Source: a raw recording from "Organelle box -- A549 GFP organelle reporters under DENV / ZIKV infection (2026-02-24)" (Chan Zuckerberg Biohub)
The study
Live human A549 lung adenocarcinoma cells, each well carrying one GFP-tagged organelle marker, were imaged in 3D every 6 h on a spinning-disk confocal, in two uninfected control wells, a dengue virus well and a Zika virus well.

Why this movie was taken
It is one of nine fields from the Zika virus well (D1) with the MAP4 marker, part of a collection for comparing organelles and cell state across conditions; it was not chosen for what it shows. Two grey panels show the same field. Left: GFP-MAP4, a marker for microtubules, as a maximum projection that may not span the cells' whole depth (gamma 0.7; brightest parts can saturate). Right: label-free phase, one plane. 0.352 µm per pixel. Only 4 frames, at 0, 6, 12 and 18 h after the first; filming began a few hours after virus was added, dose not given. No channel reports which cells are infected. Cells can move, divide or detach unseen between frames; bleaching, drift and focus are uncorrected. Fields of one well may overlap and are not independent replicates.

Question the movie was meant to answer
In a well given Zika virus, do the microtubule marker, cell shape and cell number change over 18 h, and if so how, compared with uninfected wells?

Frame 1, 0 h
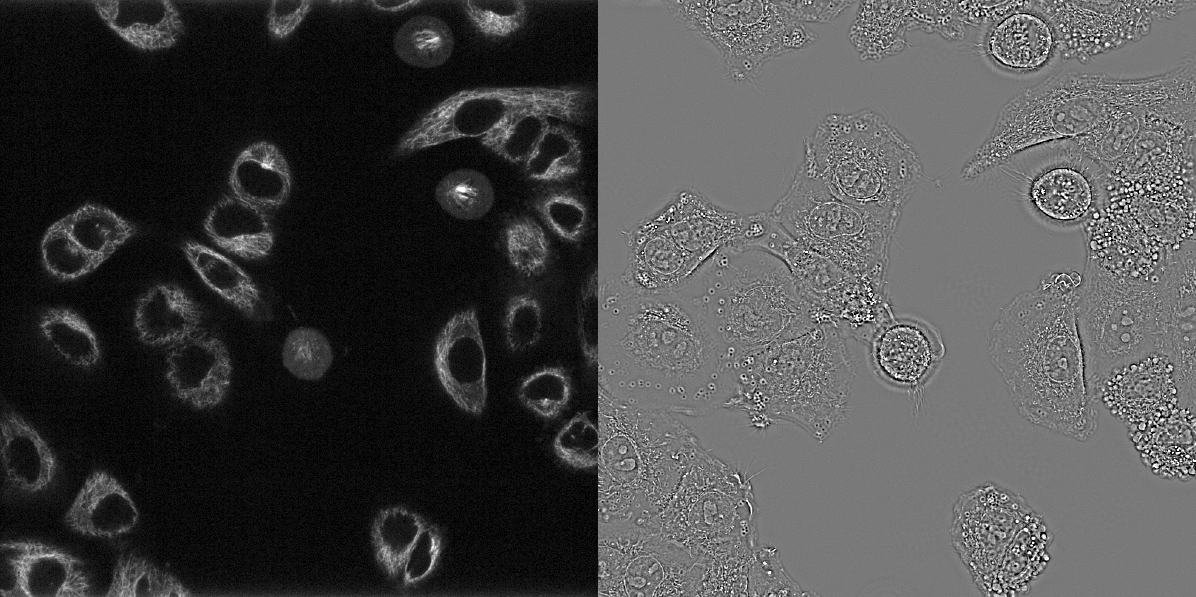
These A549 cells are lung epithelial tumour cells whose microtubules grow mainly from the centrosome and Golgi, position organelles and carry cargo. MAP4 binds along microtubules and stabilises them, so GFP-MAP4 shows the polymer plus an unbound cytoplasmic pool. Zika virus replicates on remodelled ER; in other work it gathers microtubules and intermediate filaments into a cage around a juxtanuclear replication site, and can later vacuolate and kill cells. The experiment asks whether such changes emerge here.

At this early stage the population looks healthy and proliferating. Interphase cells carry filamentous networks wrapped around MAP4-free nuclei, and one has a bright juxtanuclear focus, probably its centrosome, with microtubules radiating from it. Phase shows cells spreading well beyond the MAP4 signal; their thin margins may lie outside the projected depth. Three cells have rounded up for mitosis: two contain bright spindles and one a fainter array, perhaps at another stage or depth. Their raised diffuse signal fits the mitotic phosphorylation known to loosen MAP4 from microtubules, and retraction fibres still tether them to the substrate. Several cells are packed with round granules, perhaps lipid droplets or vacuoles. This early, without an infection reporter, those cannot be attributed to Zika virus.

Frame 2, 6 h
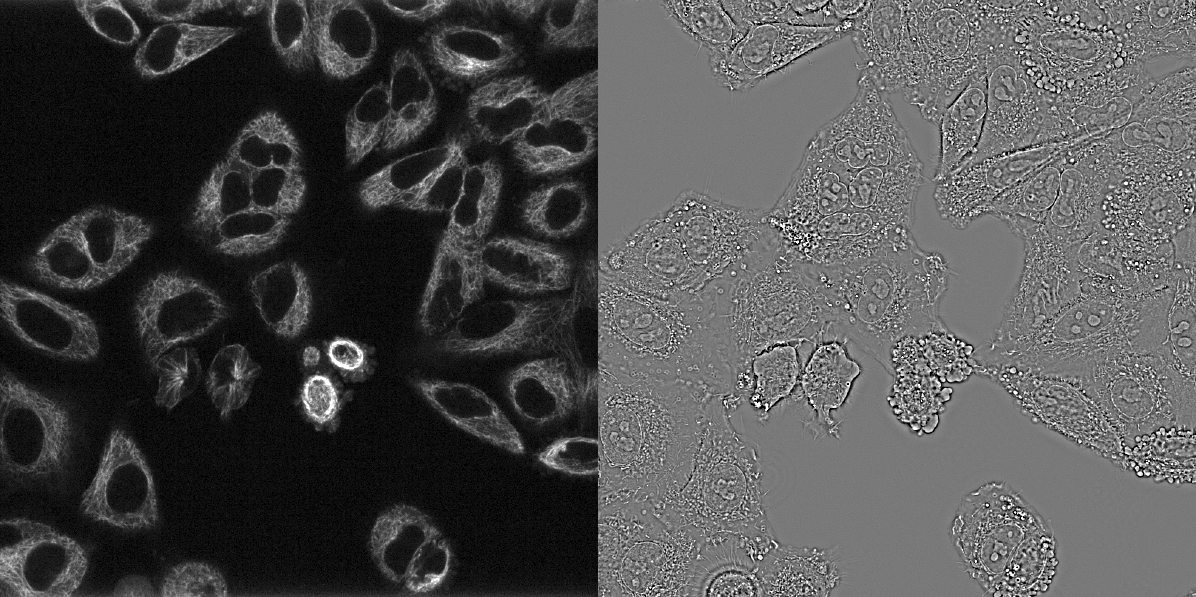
The population has kept dividing and spreading: more cells now fill the gaps, and interphase cells with filamentous MAP4 cover about a third of the field, up from a fifth. The three rounded mitotic cells are gone from their earlier positions. Two have been replaced by flat interphase cells, consistent with completed division, though six hours is too long to trace lineages. A fresh pair of small, partly rounded neighbours, each with microtubules radiating from a focus, are probably daughters rebuilding interphase arrays, and another cell, rounded with diffuse MAP4 at the field's lower edge, is probably in mitosis. The central island now packs four nuclei where two lay before, so cells there divided or moved in.

Where the third mitotic cell stood, two shrunken, heavily blebbing cells carry intense MAP4 rings, 11 to 19 µm across, in their cell bodies; the blebs outside hold only weak MAP4, and a smaller third lobe lies between them and the island. The rings resemble the microtubule network that reassembles beneath the membrane in apoptosis (PMC5713361), but violent blebbing during or after a division, perhaps an abnormal one, would also fit, and one frame cannot separate them. Neither can be assigned to Zika virus. Several nuclei look notched or paired, but no distinct juxtanuclear cage of the Zika type is evident among spread cells.

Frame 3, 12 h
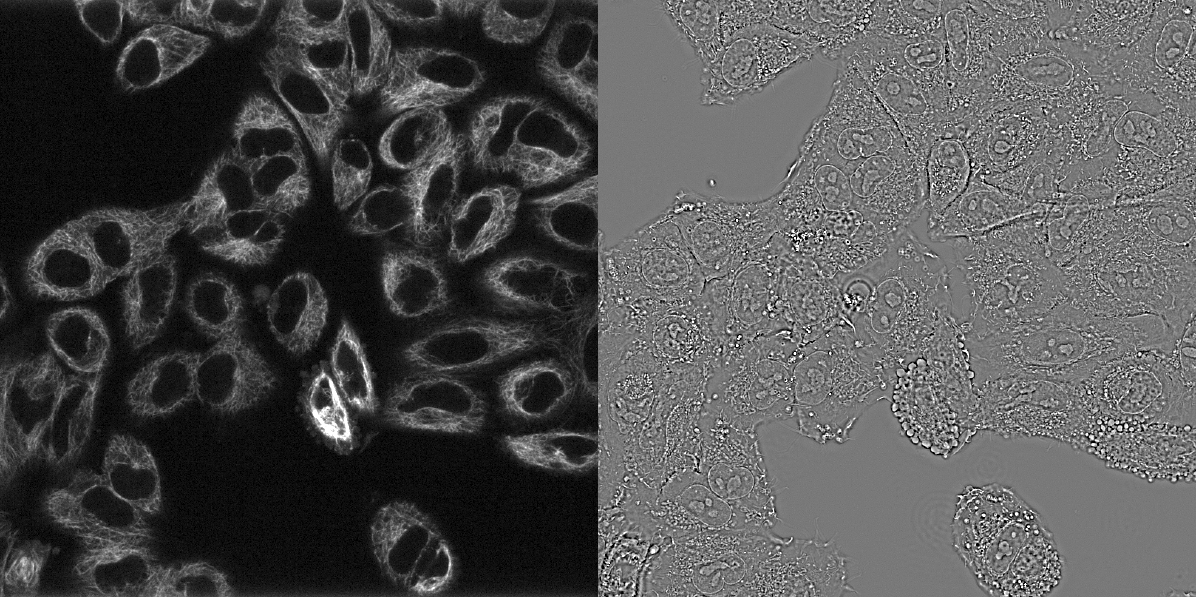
The blebbing pair has survived. Both cells are now elongated and respreading side by side, with MAP4 filaments surrounding nucleus-shaped voids, which argues against apoptosis at 6 h. Violent blebbing during or after division, followed by recovery, fits better, although identity across six hours is inferred. Their MAP4 remains unusually intense, perhaps because the cells are still thick or their microtubules bundled, and their margins are still studded with beads; weak MAP4 inside some of these suggests cytoplasm-filled blebs. The third lobe is no longer distinct. A small refractile body with very faint MAP4 beside the central cells may be a shed fragment or a dead cell, of unknown origin.

The neighbouring pair with radial arrays has flattened into two interphase cells with broad networks, supporting the earlier suggestion that they were daughters rebuilding their microtubules. Spreading, migration and probably further divisions have closed much of the gap between the cell groups. A compact cell at the lower left with a bright central MAP4 array may be mitotic. The isolated granular island stays apart; its two large MAP4-free spaces match two nuclei in phase, so it is a pair of adherent cells or one binucleate cell. Some nuclei are indented beside dense MAP4, but similar shapes were present earlier, so no clear Zika-type cage or virus-linked cell loss has emerged.

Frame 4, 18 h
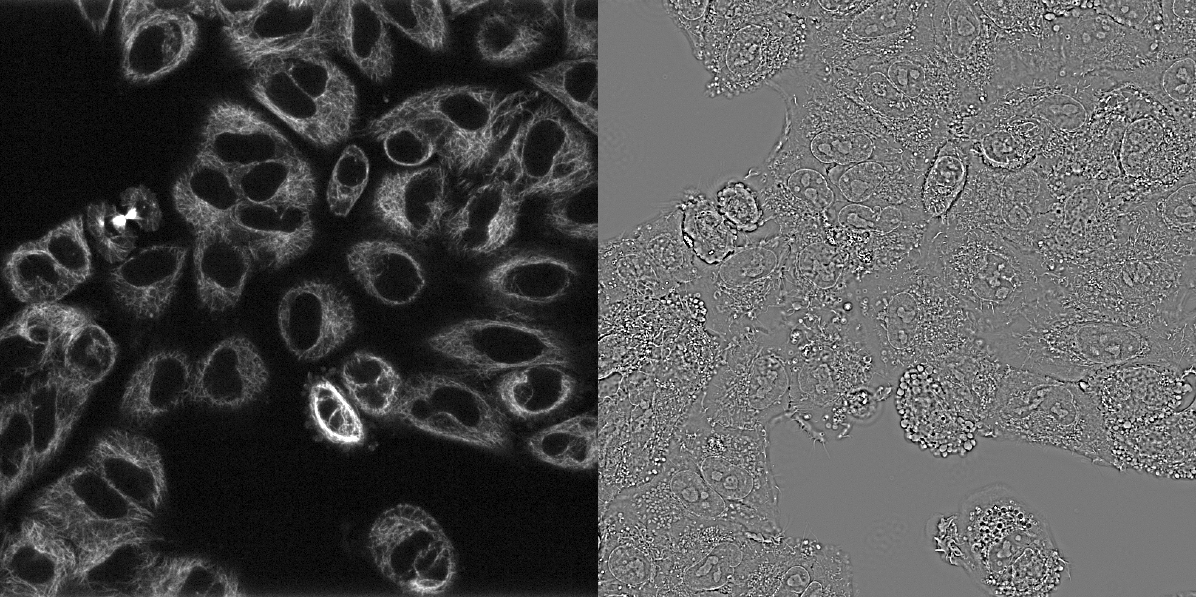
The population is still cycling at 18 h. At the edge of the left-hand group, two still-compact cells are in late cytokinesis: MAP4 is concentrated in two wedges meeting at the bridge between them, as expected where antiparallel microtubules bundle around a midbody. Finer filaments already fan through their cell bodies, in the larger one from a bright focus, so interphase arrays are starting to rebuild before the cells separate.

The unusual pair is diverging. One cell keeps an intense, compact MAP4 ring and beaded margin, so lasting stress or slow death remains possible. Its partner's MAP4 has dimmed to about its neighbours' level, and its coarse network makes a shorter, rounder outline around several voids; yet phase shows it flat among its neighbours, with no beads or rounding halo, so it has probably recovered further. In the isolated two-nucleus island, round vacuoles or droplets now crowd beside one nucleus, with MAP4 filaments threading between round gaps, and granular material lies next to it, perhaps shed fragments. This may be deterioration, but focus alters how droplets look.

Elsewhere, filamentous networks persist, cell cover has barely grown since 12 h, and four nuclei remain packed in the central island, without visible fusion. Indented nuclei beside dense MAP4 could suit a Zika-type cage, but they predate this interval and also occur in uninfected wells. Overall, the field shows no general microtubule collapse or cell loss.

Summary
A549 cells use microtubules to organise the cytoplasm in interphase, then dismantle that array and build a spindle to divide. GFP-MAP4 reports the polymer and, more diffusely, its unbound pool. At 0 h, filamentous networks surrounded the nuclei, while three rounded mitotic cells held spindles or a fainter array. By 6 h those cells had left their positions, and a new pair carried radial arrays, probably rebuilding after division. By 12 h a pair at that site was flat, with ordinary interphase networks. Meanwhile cells spread, moved and probably divided, filling much of the open substrate. At 18 h another pair was in late cytokinesis, with MAP4 concentrated at the bridge and fine arrays already regrowing.

A few cells departed from this cycle. Two blebbing cells with intense MAP4 rings appeared at 6 h and had partly respread at 12 h; by 18 h one kept its ring and beaded margin while the other had dimmed and lay flat. An isolated granular island with two nuclei had crowded droplets or vacuoles and material beside it by 18 h. Most cells kept filamentous networks throughout.

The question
Within this field, cell number and crowding change, but the microtubule marker does not collapse. MAP4-filled area rises from 19% of the field at 0 h to 32% at 6 h and 41% at 12 h, then holds at 42%; detectable nuclei roughly double by 12 h. Division contributes, but migration into the field may too. Mean MAP4 brightness within that area stays steady. Networks look broader from 6 h, although focus or projected depth could contribute because phase already showed spread margins at 0 h.

Compared with uninfected wells, I see no Zika-specific change. Three uninfected fields also fill in, their MAP4 area rising about 1.5-fold by 12 h against 2.1-fold here; two other Zika fields show about 1.4- to 1.5-fold, one of them with unstable focus, so the faster filling looks like field-to-field variation. Uninfected cells also include granular, beaded cells, closely packed nuclei and nuclei indented beside dense MAP4. A microtubule cage has been reported within 20 h of Zika infection (reviewed in PMC11891074), so the later frames could fall in its window, but indented nuclei alone do not establish one. With few fields and no infection marker, a modest effect, or one in a few infected cells, cannot be excluded.

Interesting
1. The blebbing pair at 6 h, with a smaller third lobe, stood where a cell was mitotic at 0 h, and intense MAP4 persisted in one cell to 18 h. This could mean abnormal or stressful division, microtubule bundling or slow death. I am fairly sure of the phenotype, but unsure of its lineage and cause. Imaging every few minutes with DNA and caspase reporters, plus later viral-antigen staining, would separate these.

2. Granule-packed cells stand out from smooth neighbours at 0 h. Granules thin out on the right by 12 h, though cells at that edge stay packed, and they increase at the lower left. Similar cells occur in uninfected wells, so they are not a Zika signature. Cells may gain or disperse lipid droplets, vacuoles or surface blebs, or move or shift focus. Confidence is moderate for the cell-to-cell difference and low for clearance. Lipid, lysosome and membrane dyes with tracking would test it.

3. Four nuclei stay closely packed in the central island from 6 to 18 h, where only two lay at 0 h, and some have lobed outlines. They could belong to tightly adherent sisters or to multinucleate cells. I am unsure which; membrane and DNA labels in 3D would decide.

